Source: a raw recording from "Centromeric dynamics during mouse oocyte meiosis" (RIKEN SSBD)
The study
Raw confocal time-lapses of mouse oocytes in meiosis, collected to follow SUMO, PIAS ligases, Sgo2 and PP2A at centromeres, and centromeric cohesion. The SUMO set includes SUMO2 and SUMO3 in a conjugatable form (gg), and SUMO3 in a form that cannot be conjugated to other proteins (ga), presumably as a control.

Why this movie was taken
It is one of several recordings of the conjugatable SUMO3, identified from the folder name, and one of two from its session, probably consecutive parts. Green is tagged SUMO3; magenta is not named but is probably H2B-mCherry, marking chromosomes. Each frame is a maximum projection of 10 planes 2.7 µm apart, so depth is lost and overlapping signals may not touch. There are 112 frames, about 6.62 min apart, from 0 to 734.4 min; the stage at time 0 is not recorded. The field is 30 µm (0.085 µm per pixel). Three frames are missing and black. Images are smoothed, with gamma 0.8 and fixed contrast per channel; bleaching is uncorrected. Jumps of the whole field are probably microscope re-centring. No treatment is stated.

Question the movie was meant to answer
Where is conjugatable SUMO3 found relative to the chromosomes during oocyte meiosis, and does this change with time?

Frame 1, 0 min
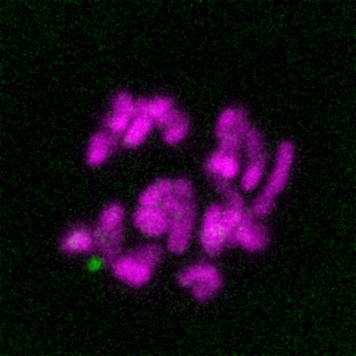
The chromosomes of this mouse oocyte are already condensed but not yet lined up, which fits early prometaphase of meiosis I, shortly after nuclear envelope breakdown. The chromatin marker, probably H2B-mCherry, shows thick rods and bent bodies scattered over about 20 µm with no plate. They are probably bivalents, paired homologues held together by crossovers and by cohesin along their arms; a mouse oocyte has 20, but overlap in the projection prevents a count.

Normally, a spindle assembled without centrosomes gathers and bi-orients the bivalents. Separase then cuts arm cohesin and the homologues part, while Sgo2 and PP2A protect centromeric cohesin so that sister chromatids stay joined until meiosis II. SUMO ligases such as PIAS proteins attach SUMO to target proteins, and the tagged SUMO3 here can be conjugated, so its accumulation may mark sites rich in modified proteins. Signal alone cannot separate conjugated from free SUMO3.

SUMO3 is weakly enriched on the chromosomes, about 1.8 times the level just outside them. It forms small foci on several bivalents, the clearest on one at the cluster's edge and on another across the group; they could be centromeric, but no centromere is labelled. The strongest focus, roughly 1 µm wide, sits beside chromatin and could be a leftover nuclear body or an aggregate. Elsewhere the signal is weak and fairly even, with no nucleus-shaped pool, supporting envelope breakdown.

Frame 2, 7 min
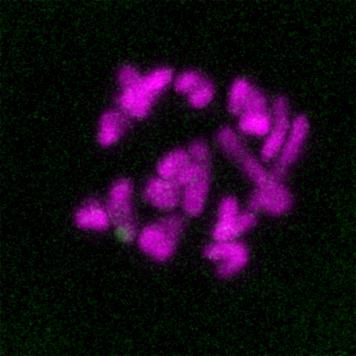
The bivalents are still in prometaphase, being jostled individually rather than gathered onto a plate. Much of the displacement is shared by the whole group, which could be drift of the oocyte or stage, but neighbours also shift by a micron or so relative to each other. The curved bivalent at the cluster's edge now stands clear of its neighbours, and a long rod, partly hidden before, lies exposed across a gap. It may have rotated into view or been stretched. Microtubules growing around the chromatin probably drive these movements, but neither they nor kinetochores are labelled, so attachment cannot be judged.

The SUMO3 focus is much dimmer and now overlaps the end of a nearby bivalent. It may be dispersing or losing SUMO3, or have moved partly between the imaged planes; the projection cannot show whether it touches the chromosome. The weak SUMO3 speckle on other bivalents persists but is already fainter, about 1.5 times the level around them, so a centromeric pattern is not building up.

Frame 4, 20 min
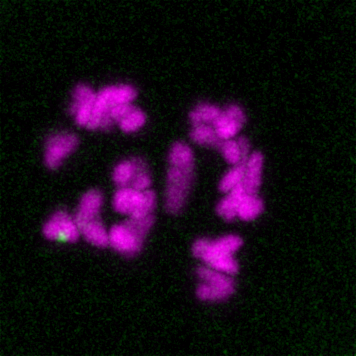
The bivalents are still in prometaphase and are regrouping without congressing. Neighbours now bunch into clumps separated by wide gaps, yet the whole set still spans nearly 20 µm and no plate has formed. One thick bivalent has come away from its central neighbours and lies alone. The long rod that crossed the gap first swung round and then merged with the group at its far end, so it was probably being pivoted or pulled, though tilting in depth could also shorten it. Growing microtubules pushing and catching chromosomes would explain such uneven movements.

The SUMO3 focus brightened again, then shrank where it overlaps the outermost bivalent. This argues against the dispersal I suggested earlier: its brightness probably varies as it moves between the widely spaced planes. It has shifted about 2.5 µm relative to that bivalent, having overlapped a different one before, so it is probably a mobile body rather than a centromere. The small foci on other bivalents were still visible at 13 min but have mostly faded by 20 min, so chromosomes are probably losing their early SUMO3.

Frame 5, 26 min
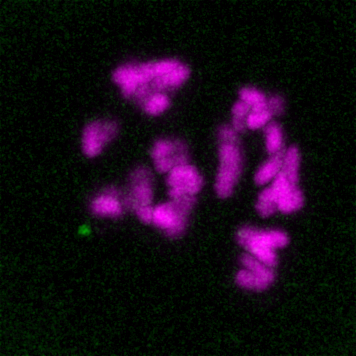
The bivalents remain in prometaphase, and their movements relative to one another are now small. Most of the displacement is a shift of nearly 4 µm shared by the whole set, probably oocyte drift or re-centring. Within that, the bivalent that had come to lie alone in the middle has moved well under a micron toward the neighbouring group, and its end now overlaps that group in projection. Several others look reshaped, probably because they are pivoting or tilting. The set is no more compact and has no common axis, so microtubules are still probably repositioning bivalents individually.

The SUMO3 focus is now clear of all chromatin, having moved a little over 2 µm relative to the outermost bivalent it overlapped. This strengthens the case for a mobile body in the cytoplasm or spindle region rather than a centromere, though its composition is unknown. One bivalent tip shows a hint of SUMO3, too close to background to call centromeric.

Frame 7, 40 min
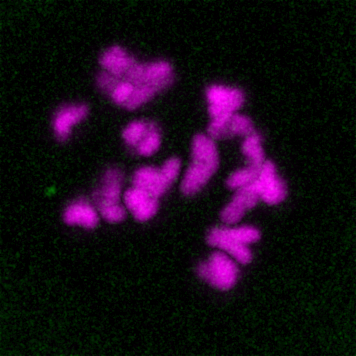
The bivalents are still in prometaphase and are being reoriented one by one rather than brought together. The whole set still spans about 20 µm, with no plate. Allowing for a shared shift of over 2 µm, probably drift, the central bivalent has separated from the group below it by about a micron, so its slight approach last time was not lasting capture. It now shows two lobes, perhaps its paired homologues seen after rotation, though these could be two overlapping bodies. The long rod has bent and looks thicker, and a bivalent on the far side has swung out toward the lowest group. Unseen microtubules pushing and pulling on arms and kinetochores probably cause this uncoordinated turning.

The SUMO3 focus moved about 4 µm around the outermost bivalent early on, then held its relative position while dimming. This again suggests a mobile body; the dimming may reflect a change in depth. No centromeric SUMO3 foci are clear.

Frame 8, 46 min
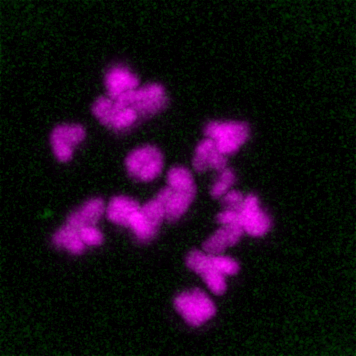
The bivalents are still in prometaphase, exchanging neighbours rather than forming a plate. Apart from a shared shift of over 2 µm, probably drift, those on the long rod's side moved inward by about a micron relative to the far side. The rod closed its gap with the lower middle group and now overlaps it in projection. Meanwhile, the set narrowed slightly in that direction but lengthened across it, and the lowest bivalent parted from its neighbours, so this is not overall gathering. An elongated bivalent also left the middle group, tilting over the outermost one. Uneven forces from unlabelled spindle microtubules probably explain these opposing movements.

The central bivalent's two lobes have blurred into one round body, probably because it turned again; I cannot tell whether they were its homologues.

The SUMO3 focus is fainter and more diffuse but kept its place beside the outer bivalents, so it is not always mobile. SUMO3 on the chromosomes is now only faintly above its surroundings, about 1.4 times, with almost no foci left; their early signal has nearly gone.

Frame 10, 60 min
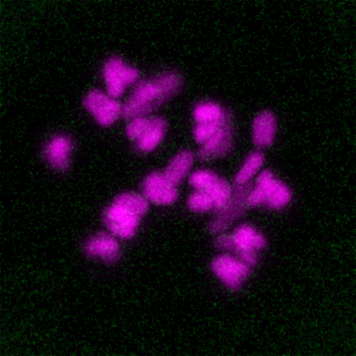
The bivalents are still in prometaphase, now separating into more distinct bodies while much of the set turns together. The outer bivalents first shifted nearly 2 µm together, then swept round in the same sense by roughly 8-10°. This could be the oocyte rolling or the developing spindle turning; without labelled microtubules I cannot tell which. Local forces act too: the central bivalent closed its gap with the upper group, a C-shaped body parted from the rod beside it, and an oval bivalent emerged alone at the far side. Some crossing bivalents cannot be followed with certainty. The set still spans about 20 µm, without a plate.

The central bivalent shows two lobes again while remaining one separate body, which favours paired homologues over chance overlap.

The SUMO3 focus stayed outside the chromatin, then disappeared, probably by leaving the imaged planes or dispersing. SUMO3 shows no clear build-up on chromosomes.

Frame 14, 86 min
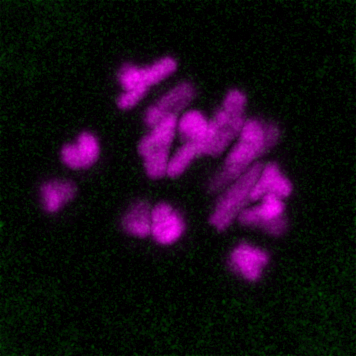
The bivalents are beginning to share an orientation, the first sign in this movie that forces on them are becoming organised along one axis. Several lengthened and turned nearly parallel, first on the side near the long rod by about 73-79 min, then across much of the upper group by 86 min. They now stand side by side in a loose, curved band, with their long axes roughly across it. In hindsight, a few rods already leaned this way at 60 min.

In other mouse oocyte studies, bivalents form such a belt around the spindle as it becomes bipolar. That is probably starting here, with microtubules stretching homologues toward opposite sides, although tilting into the image plane would also lengthen them, and attachment is not visible. Congression is incomplete: five or so compact bodies lie off the band, and the set still spans about 20 µm.

The SUMO3 focus has not returned, and SUMO3 remains unenriched on chromosomes, including the stretched ones.

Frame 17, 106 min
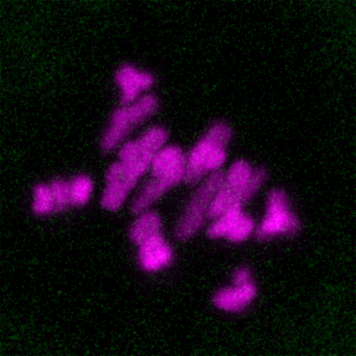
The spindle forces are probably becoming more bipolar: more bivalents now share one orientation, and several stragglers are being drawn toward the group. Elongated bivalents lie roughly parallel across a straighter band. At its upper end, an overlapped body resolved into a V-shaped bivalent and a parallel rod by 93 min. Such alignment fits homologues being pulled toward opposite poles, but without labelled kinetochores or microtubules bi-orientation remains an inference.

Two compact bodies on one side met by 99 min and formed a bar with brighter ends, while their gap to the band shrank from over 3 µm to under 1 µm. Nearby, a touching pair swung round and reached a rod's end in projection. These are probably congressing, though merging hides their identities. Congression is uneven: the lowest bivalent fell further behind, a triangular one parted from the band's end, and the set still spans about 20 µm.

SUMO3 remains unenriched on chromosomes, so emerging alignment brings no detectable centromeric accumulation.

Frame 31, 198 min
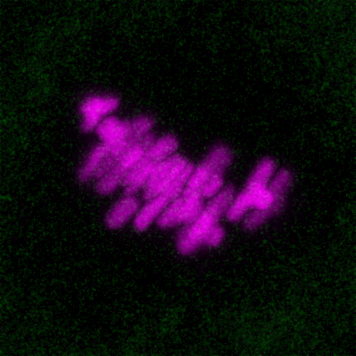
The bivalents have largely congressed into a broad metaphase-like belt, so spindle forces are now probably close to bipolar. Most of this happened by 152 min. The two-body bar came apart: its inner body reached the group by 119 min and the outer one by 139 min. The lowest bivalent straightened into a rod parallel to the others, then joined by 152 min. Such stretching during capture fits homologues being pulled toward opposite poles while crossovers and arm cohesin hold them together.

After 152 min the belt mainly tilted and reshuffled; it remains nearly 20 µm long and loosely packed, so alignment is incomplete. The triangular bivalent at one end stayed compact beside the rods, perhaps not yet bi-oriented. Cross-shaped bodies at 198 min could be bivalents with a single crossover, or overlapping neighbours. No homologue separation is evident.

SUMO3 remains unenriched on chromosomes despite this congression. Within about 3 µm of them its signal is less than half as bright as 8 µm away, so it is clearly depleted there, possibly by exclusion from the spindle region.

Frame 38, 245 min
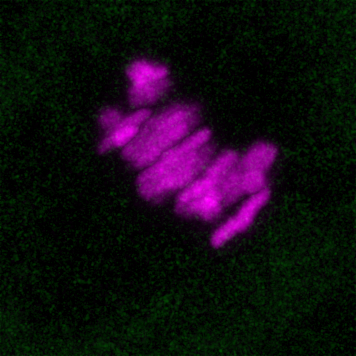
The bivalents are settling into a more orderly metaphase-like plate, suggesting that opposing spindle forces are becoming better balanced. The belt straightened and shortened slightly to about 17 µm, and its parallel, stretched bivalents now stand nearly square to it. The gap that isolated the far group closed as its members packed against the middle bivalents.

The plate's ends are still being adjusted. At one end, a slender bivalent about 6 µm long swung out from the overlapped group by 225 min, stood clear by 238 min, then came back beside the plate, still parallel to the others. At the other, the triangular bivalent and a compact neighbour first stretched into a chain, then bunched by 238 min into a clump beyond the band. These may lack stable bi-orientation, or be seen end-on.

No homologues have separated, so arm cohesion probably persists. SUMO3 forms no centromeric foci; any faint speckle over the plate is close to background. Its depleted zone persists on both sides of the plate, still fitting partial exclusion by the spindle.

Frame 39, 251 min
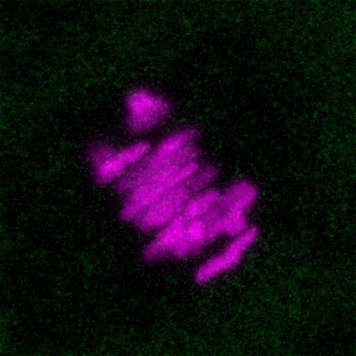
The bivalents are held in a metaphase-like plate that is moving mostly as one unit, while neighbours inside it slide along one another. The whole set shifted by about 3 µm, probably oocyte drift or re-centring. It also turned by roughly 5°: the plate and the slender end bivalent rotated together in the same sense, which fits a turning spindle or a rolling oocyte.

Within the plate, the gap between the two middle groups closed, so their parallel rods now pack side by side, and the neighbouring overlapped group spread into several distinguishable bodies. Balanced poleward pulling with small adjustments of individual bivalents would explain this, although tilting in depth could contribute. The slender bivalent kept its gap and orientation, while the clump at the opposite end stays compact and slightly more separate, so it has not been incorporated.

No homologues have separated. SUMO3 still forms no centromeric foci, and its depleted zone around the plate persists.

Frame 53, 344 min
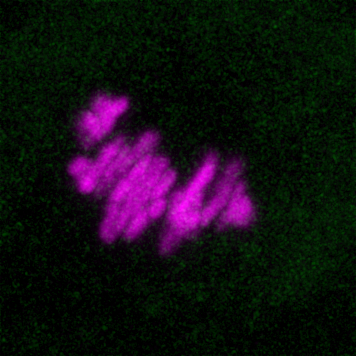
The bivalents are still held in metaphase I, but their plate is unsettled, and a few still appear poorly balanced between the poles. The slender end bivalent drew in and overlapped the plate by 298 min, making it more compact. This did not last: after 311 min the plate and its rods turned together by roughly 10-15°, probably as the spindle or oocyte rotated. By 344 min a wedge-shaped gap had opened between the middle and far groups, where the rods splay unevenly.

The end clump resolved into two bodies at 284-298 min, then overlapped again; it remains outside the main plate. A compact body beside one face of the plate repeatedly left and returned: it touched the plate at 271-284 min, stood just clear at 291-304 min and again around 324-337 min, and touched it at 344 min. It could be a bivalent pulled mainly toward one pole, or one seen end-on.

No homologue separation is evident, so arm cohesion probably persists. SUMO3 still shows no centromeric foci. Its depleted zone remains but is becoming shallower, as the signal near the plate has risen to about two thirds of that farther out.

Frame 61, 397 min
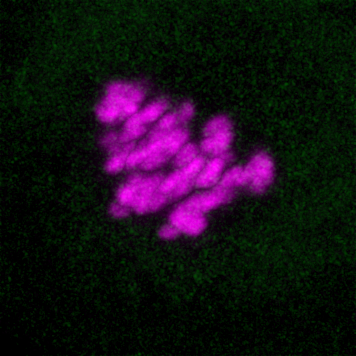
The bivalents remain in metaphase I, packing together and then spreading along the probable spindle axis. The wedge-shaped gap closed by 351-364 min, and by 377 min nearly all the rods lay side by side. Their common axis wavered by 10-20° without a steady turn, so the plate was rocking rather than rotating.

The two bodies of the end clump parted to about 6 µm by 371 min, roughly along the rods' axis, then rejoined beside the plate by 390 min. This fits unstable attachments pulling them toward opposite poles; their return argues against irreversible homologue separation. The body at the far end remains outside.

By 390-397 min, the plate had loosened and broadened by a few microns: compact bodies protrude from both faces, and clefts separate the rods. This could be renewed imbalance, tilting, or the start of homologue separation. Chromatin still fills the middle and no two sets have formed, so anaphase cannot be called.

SUMO3 shows no centromeric foci and is still slightly depleted at the plate.

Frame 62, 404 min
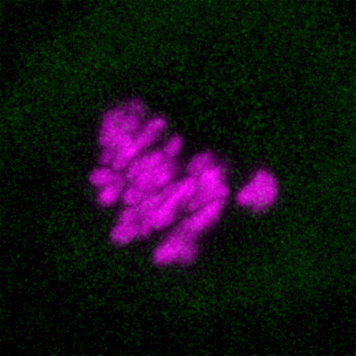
The bivalents are still in metaphase I, and most are being drawn back together while one body is pulled off the plate. Beyond a shared shift of over 2 µm, probably drift, the compact body on one face moved back against the rods, and the clefts among the middle rods narrowed. This weakens my suggestion that homologue separation was starting, and favours another cycle of imbalance and correction.

The outermost body on the same side moved farther from the plate, roughly along the rods' axis. Its narrow overlap with the plate became a gap of about half a micron, and its tapered end points back toward the rods. It is probably a bivalent pulled mainly toward one pole; a lost connection between homologues is possible but cannot be shown here. On the opposite face, a two-lobed body now stands out more clearly, perhaps through rotation.

SUMO3 still forms no centromeric foci, including on the isolated body, and remains depleted around the plate.

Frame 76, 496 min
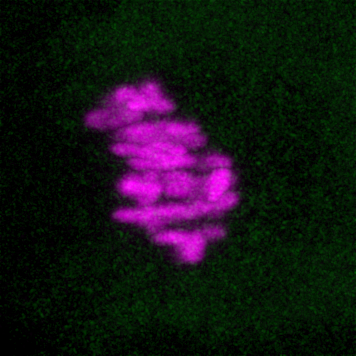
The spindle is recapturing its stray body and aligning the bivalents under more even tension, still in metaphase I. Recapture was not smooth: the isolated body touched the plate again at 410-417 min, was pulled back off by over 1 µm at 423-430 min, then met the end of a rod by 443 min and was drawn inward. By 483-496 min it lay against the plate's face, overlapping the rods but not centred. This fits repeated correction of a mainly one-pole attachment and weakens the case for a lost homologue connection, though a univalent could also return. The two-lobed body on the opposite face was absorbed by about 437 min.

The rods turned together by roughly 45°, probably with the spindle or oocyte, and now lie nearly parallel. One spans about 10 µm, probably strongly stretched or two bivalents overlapping end to end. Both ends of the plate remain irregular. Bright bodies on opposite faces now flank dimmer chromatin, but most rods still cross the middle, so anaphase has not begun.

SUMO3 remains without centromeric foci, but its depleted zone has nearly filled in: the signal over and beside the plate now almost matches that farther out.

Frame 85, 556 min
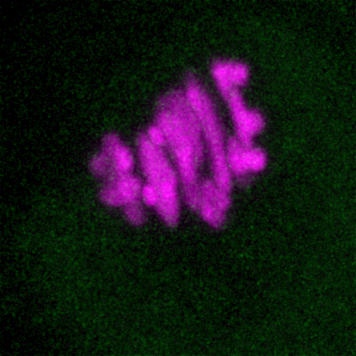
The spindle or the whole oocyte is turning while the bivalents remain under strong opposing tension in metaphase I. The rods stayed nearly parallel as they swung about 75° in the same sense, slowly until 516 min and faster afterwards. The longest dense tracts now span 12-13 µm, compared with about 10 µm before. This fits greater poleward stretching, although tilting into the image plane or end-to-end overlap of bivalents could also lengthen them.

Correction at the plate's edge is incomplete. A compact body, possibly the recently recaptured one, bulged from one face by 529 min and was nearly clear by 536 min. By 543 min it lay beside a small neighbour, and it probably now forms the last lobe of a chain at the plate's end. This end chain and the clump at the opposite end are separated from the middle rods by clefts. Chromatin still crosses the middle of the plate, so homologue separation is not evident.

SUMO3 forms no centromeric foci, but it is no longer depleted near the chromosomes. At 543-556 min its signal begins to follow individual rods faintly, perhaps the start of renewed association with chromatin.

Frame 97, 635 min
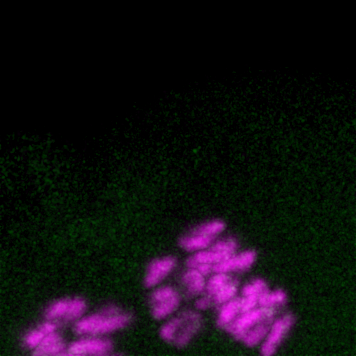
The oocyte has entered anaphase I: homologous chromosomes part between 629 and 635 min. Before that, the end clumps packed into a straighter plate by 569-582 min, and the rods turned together by about 90°, with the spindle or oocyte. The plate broadened after 595 min, and by 622 min clefts split some rods, but the rods still crossed the plate at 629 min.

By 635 min, rods near 10 µm long have given way to bodies mostly 3-4 µm long in two groups, one cut off by the field edge. This fits separase cutting arm cohesin, with the bodies probably being sister pairs held by protected centromeric cohesin. Three bodies lie on the inner side of the larger group, possibly lagging or spread in depth. The spindle is near the cortex, and the oocyte's curved edge has a notch facing the gap between the two groups at 635 min, probably the first sign of the polar-body furrow.

SUMO3 returned to the chromosomes before they parted. Its signal over them rose from about equal to the surroundings at 556 min to 1.4-1.5 times higher by 622-629 min, following the rods. The chromatin marker did not brighten, so bleed-through is unlikely. By 635 min a few small foci appear, mostly in the poleward half of the larger group, where centromeres should lie. No SUMO3 band lies between the two groups.

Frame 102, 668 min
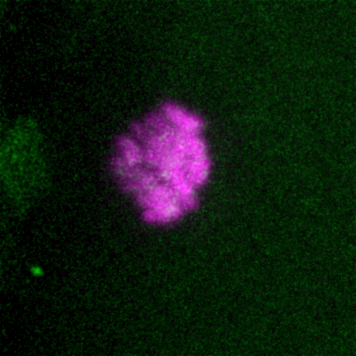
The oocyte has completed homologue separation and is probably passing from anaphase I into telophase I. The gap between the two sets widened from under 2 µm to roughly 7 µm by 642 min, over 10 µm by 648 min and about 14 µm by 655 min, as the other set left the field. The three inner bodies closed up with the larger set by 642-648 min, so any lag was brief. The notch in the oocyte's edge deepened, and by 655-662 min a dark groove separates it from a rounded mass of cytoplasm around the departing set, so the polar body is being pinched off.

The remaining set shortened from about 13 to 10 µm, mostly by 655 min, and its rods then merged into one clump. In other mouse oocytes, chromosomes cluster like this without rebuilding a nucleus before meiosis II. Sister chromatids are probably still joined, but cannot be resolved.

SUMO3 forms distinct foci under 1 µm on the chromosomes at 642-648 min, biased toward the poleward side, and then becomes dense speckle reaching over twice the surrounding level by 662 min. Mouse centromeres lie near chromosome ends and lead poleward, so centromeric enrichment is likely; the unchanged chromatin marker argues against bleed-through. Bright SUMO3 specks also appear at or beyond the oocyte's edge and may be debris. At 668 min a compact SUMO3-rich patch without chromatin shows at the field edge, beside the groove. It could be the spindle midzone condensing into a midbody, though microtubules are unlabelled.

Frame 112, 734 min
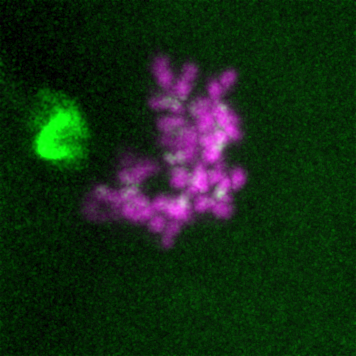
The oocyte is probably moving from the brief telophase I state into prometaphase II without rebuilding a nucleus. Its chromosome clump reshapes into a crescent by 701-715 min, then opens into bodies spread over about 16 µm by 734 min, fastest after 721 min. Several are two-lobed, fitting sister chromatids still joined at protected centromeres, while a new spindle probably pulls them apart from their neighbours.

SUMO3 stays concentrated on the chromosomes, and its foci, under 1 µm wide, sharpen: by 715-721 min they are about twice as bright as the chromosome average. Some lie on dim chromatin, which argues against bleed-through and strengthens the case for centromeric enrichment, though centromeres are unlabelled and conjugation is not proven.

The SUMO3 patch outside the chromosomes, now fully in the field and about 7 by 5 µm, brightens sharply without becoming smaller. It looks ring-like at 701 min and cup-shaped by 734 min, although its centre saturates from 708 min. It still lacks chromatin and lies between the chromosomes and the probable polar body, so it is probably a midbody, where dividing cells stay linked, though microtubules are not visible.

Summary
The oocyte uses spindle forces to line up its bivalents, then separates homologues while sister chromatids probably stay joined. From 0 to 60 min the bivalents were scattered over about 20 µm and jostled individually, fitting prometaphase I. From 86 min they began to share one orientation, and by 152 min most had congressed into a loose belt, as on a spindle becoming bipolar (PMC12457643). From about 245 to 595 min the oocyte held a restless metaphase I plate: the plate turned repeatedly, and bodies left and rejoined it. Homologues parted between 629 and 635 min, fitting separase cleavage of arm cohesin, and a notch and groove in the oocyte's edge then marked polar-body formation. The sets were over 10 µm apart by 648 min, then the remaining chromosomes clustered. By 734 min they had spread again as two-lobed bodies without rebuilding a nucleus, probably entering prometaphase II with protected centromeric cohesion. Microtubules, kinetochores and cohesin were unlabelled, so these mechanisms are inferred.

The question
SUMO3 changes place with time. At 0 min it was weakly enriched on chromosomes (about 1.8 times the surroundings, with small foci), and this faded by about 60 min. It was then depleted around the congressing chromosomes (198-298 min), and this zone filled in by about 500-550 min. SUMO3 returned along the rods before anaphase (1.4-1.5 times by 622 min). Distinct foci, biased toward the poles, formed at 635-648 min and persisted to 734 min. The chromatin marker did not brighten, so bleed-through does not explain the return. Two other conjugatable SUMO3 oocytes also regained it before anaphase. In the one non-conjugatable oocyte that divided, late chromosome signal stayed close to its surroundings, without comparable foci. This suggests that the late accumulation needs conjugation, but that is one cell, shown at a different contrast. The foci are probably centromeric; no centromere marker confirms it, and rising overall SUMO3 may contribute.

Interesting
1. SUMO3 concentrates in a chromatin-free, ring- or cup-shaped structure after anaphase (668-734 min), probably a midbody. In another conjugatable oocyte, a trailing chromatin thread runs into a similar SUMO3-rich band at the furrow, which supports this. Worm oocytes concentrate SUMO in the central spindle in early anaphase (PMC6679583), but no band was seen here then. Enrichment is certain, identity fairly likely. Label tubulin and a midbody protein, and image the same site with SUMO3ga.

2. A body detached from the plate touched it again at 410-417 min, was pulled off by over 1 µm at 423-430 min, and returned by 443 min, well before anaphase. This could be correction of a mainly one-pole attachment, with the checkpoint perhaps delaying anaphase. Return is fairly sure; the mechanism is not. Image kinetochores, microtubules and Mad2 in 3D, and inhibit Aurora B/C.

3. A SUMO3 focus of about 1 µm changed position among the outer bivalents, then vanished by 60 min. It could be a nuclear-body remnant or an overexpression aggregate. Early mobility is likely. Specks seen from about 642 min first lie at or beyond the oocyte's edge, so they are probably unrelated. Stain for endogenous SUMO2/3 and PML, vary the expression level, and use finer z-steps.

